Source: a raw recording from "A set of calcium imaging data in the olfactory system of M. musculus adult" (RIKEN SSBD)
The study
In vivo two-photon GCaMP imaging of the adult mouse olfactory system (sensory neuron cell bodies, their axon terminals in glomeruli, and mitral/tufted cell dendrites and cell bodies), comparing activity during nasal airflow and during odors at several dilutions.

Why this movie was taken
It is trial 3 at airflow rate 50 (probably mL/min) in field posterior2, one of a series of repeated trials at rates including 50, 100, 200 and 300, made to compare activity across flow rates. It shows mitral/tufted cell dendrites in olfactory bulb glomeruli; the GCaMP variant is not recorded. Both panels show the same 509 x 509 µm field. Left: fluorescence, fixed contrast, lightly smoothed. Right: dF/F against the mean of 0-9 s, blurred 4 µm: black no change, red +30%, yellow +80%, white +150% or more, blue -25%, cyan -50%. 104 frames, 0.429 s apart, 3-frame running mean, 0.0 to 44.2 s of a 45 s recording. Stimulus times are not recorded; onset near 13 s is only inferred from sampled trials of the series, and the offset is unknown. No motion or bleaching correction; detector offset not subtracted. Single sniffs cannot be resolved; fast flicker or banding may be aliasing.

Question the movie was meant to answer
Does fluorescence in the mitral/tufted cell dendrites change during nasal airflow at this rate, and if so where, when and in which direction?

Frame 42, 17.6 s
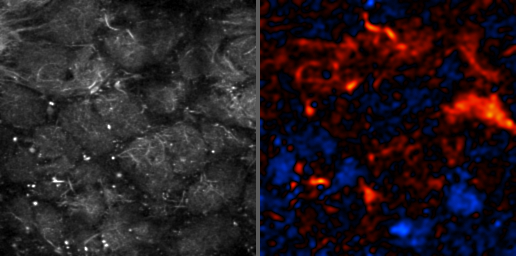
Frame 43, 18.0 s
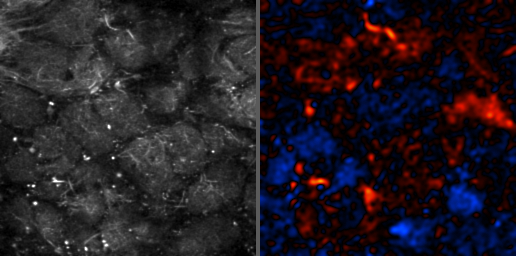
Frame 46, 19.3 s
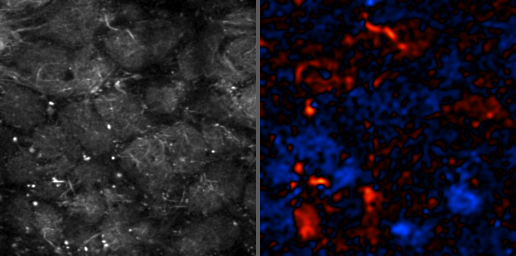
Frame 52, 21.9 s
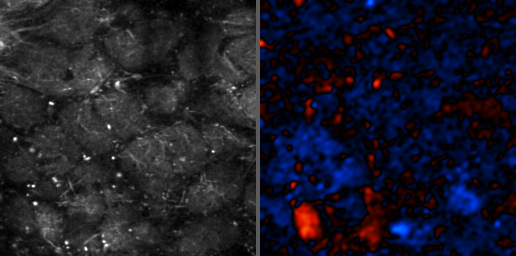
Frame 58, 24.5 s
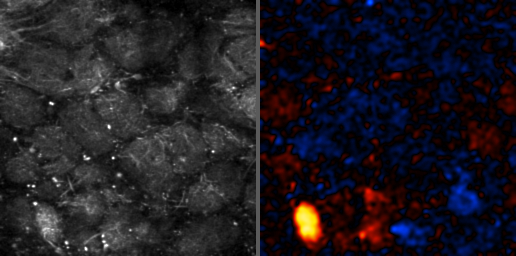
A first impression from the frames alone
One glomerulus responds weakly at flow onset, ramps and plateaus during flow, then jumps at the inferred offset. Frames: the tuft barely joins the volley and dips about 8% at 15.4-16.3 s. It climbs to 20-30% by 19.3-21.9 s, jumps from 23.6 s to about 95% at 24.9 s, and decays over about 10 s, within an unchanged outline. The notes record the same step in every other trial checked. Established: offset responses occur in some glomerular-layer neurons. Inference: rebound, release from inhibition, or returning sensory input in one receptor channel. The slow ramp plus an offset step suggests two processes, a drive that grows during flow and a brake lifted at its end.

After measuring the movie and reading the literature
One glomerulus fires when nasal airflow apparently stops
In one field of a mouse's olfactory bulb, where most units light up when air starts flowing through the nose, one unit is held down by strong flow, only partly active in weak flow, and in all six movies examined lights up most at the time the flow apparently stops.

The cause of this event is untested: no valve times, no change of flow duration, no no-flow trial and no sensory-axon recording of this glomerulus were available. What follows is one field, apparently one animal, six movies.

When air starts to move, almost every glomerulus in the field lights up within two seconds. One oval tuft at the lower left does not. In the main movie it dips slightly (-8% at 16 s), climbs to about +47%, then jumps to +145% by 24.9 s and decays over about ten seconds. It is real: the outline is fixed, all quadrants step, drift is under a pixel, nothing saturates, and the independently rendered colour panel agrees. The three-frame average blurs timing by about 0.4 s but cannot create it.

The jump occurs in six of six movies at four flow rates. At 100, 200 and 300 the rest of the field collapses to half by 23.4-23.7 s, and the tuft is half-risen by 24.0-24.4 s, which supports, without proving, that flow ends there. The ramp is not general: before the jump the tuft stands at +47 to +61% at rate 50, +13% at 100, and -9 to -12% at 200 and 300. Stronger flow holds it down. Its step is 73-102% and follows neither that level (r=0.01) nor the population's fall (r=0.24).

Release from inhibition by visible neighbours therefore fails for the tuft. At rate 50 only 8 of 1,024 grid cells fall by more than 5% at offset in all three trials, yet the tuft jumps 85-91%. Against a broader claim, a second flow-inverse glomerulus steps by only 7-35%, growing with the population's fall (r=-0.97), exactly as release would predict. So the flow-independent step belongs to one glomerulus of the two measured. Also against my reading, the tuft's step is smallest and latest at rate 300.

My preferred explanation, at 40%, is that this channel senses something moving air washes away, such as an endogenous odour, CO2 or warmth, which returns to sensory neurons recovered from adaptation. Rebound, hidden bulbar inhibition, or two processes remain viable.

Offset and inhibited-then-rebounding odour responses are established in mouse glomeruli (PMC3578271), and M/T suppression commonly mirrors reduced glutamate drive (PMC8059884). What I did not find in print is a mitral/tufted glomerulus inversely graded with nasal flow that answers its end. The probable source paper (Iwata et al. 2017) could not be opened and may plot this field. I call it a reproducible new case of a known kind.

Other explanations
1. Release from inhibition by active neighbours as sole cause, about 20%. For: tuft plateau anticorrelates with population activity (r=-0.93, n=6), and the second glomerulus's step scales with the population fall (r=-0.97), so release is a good account of THAT glomerulus. Against, for the tuft: predicted steps -6, -7, -6, 12, 43, 58% against observed 98, 98, 95, 110, 115, 91%; in the three rate-50 trials only 8 of 1,024 grid cells fall >5% at offset (2 fall >10%), against 491 cells in all of the 100-300 trials. Those few cells, unseen glomeruli and unlabelled interneurons are not excluded.
2. Post-inhibitory or intraglomerular rebound, about 22%. For: 4 of 7 INHIBITED juxtaglomerular neurons rebounded after odour (PMC3578271). Against: at rate 50 the tuft is about 50% above baseline before the step, and the step does not grow with suppression. Inhibition masked by concurrent excitation is not excluded.
3. Two processes as the reader proposed (growing drive plus a brake lifted), about 12%. A step independent of the plateau fits two components; but no growing drive is seen at 200-300, and the rate-50 ramp may be earlier relief.
4. Mechanical or pressure transient at valve closure, about 5%. The step not growing with flow and the slow decay count against it; untested.
5. Imaging or display artefact, about 1%. The 3-frame running mean blurs times by about 0.4 s and can neither make a 90% step nor a 10 s tail; the fixed contrast and offset alter percentages, not sign or order. Excerpting: the series was not sampled at random, and only the supplied movies could be opened.

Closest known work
PMC3578271 (opened): nearest. OFF responses in 3% of responding juxtaglomerular cells and 2% of responding glomerular regions, verified with three odour durations; INHIBITED cells can rebound; 8 of 492 ON cells became INHIBITED at higher concentration. Same: rare offset responders and sign switching with stimulus strength. Left as new: airflow rather than odour, M/T dendrites, inverse flow grading with a step that does not follow it. Their duration test is missing here.
PMC8059884 (passages read): M/T suppression mirrors reduced glutamate drive; odour, not flow offset.
PMC3027679 (passages read): rat double cannulation; deodorised airflow drives respiratory M/T patterns; no offset response in the passages read.
PMC13116878 (passages read): airflow-dependent basal glomerular map, cites Iwata 2017; no flow-offset response in the passages read.
PMC3610170 (passages read): apparent odour-offset responses from sniff bursts in awake mice; a warning because breathing is not recorded here.
PMC8127944 (passages read): glomerular plume tracking; deliberately omits offset.
PMC2645502 (abstract only): CO2-sensitive necklace glomeruli; a lead only.
PMC8691435 (abstract only): clean-air glomerular codes in the bee.

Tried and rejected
Drift, repeated frames, saturation, scatter from neighbours: rejected. Dependence on one rendering: rejected, colour panel agrees. Slow indicator decay: unlikely, population tau about 0.8 s against tuft 3.7-5.5 s, though the two may differ in cell type. Release from the visible population as sole cause of the tuft step: rejected, but it fits the second glomerulus. A shared 'constant step' for all flow-inverse glomeruli: rejected, true of 1 of 2. Exact constancy of the tuft step: withdrawn, it is 73-102%. Uniqueness: rejected; the second glomerulus correlates 0.79-0.86 with the tuft after 16 s. Ring-subtracted dip (-34 to -41%): discarded because it exceeds the raw dip (-6 to -16%) only by subtracting a ring that includes a strongly responding neighbour.

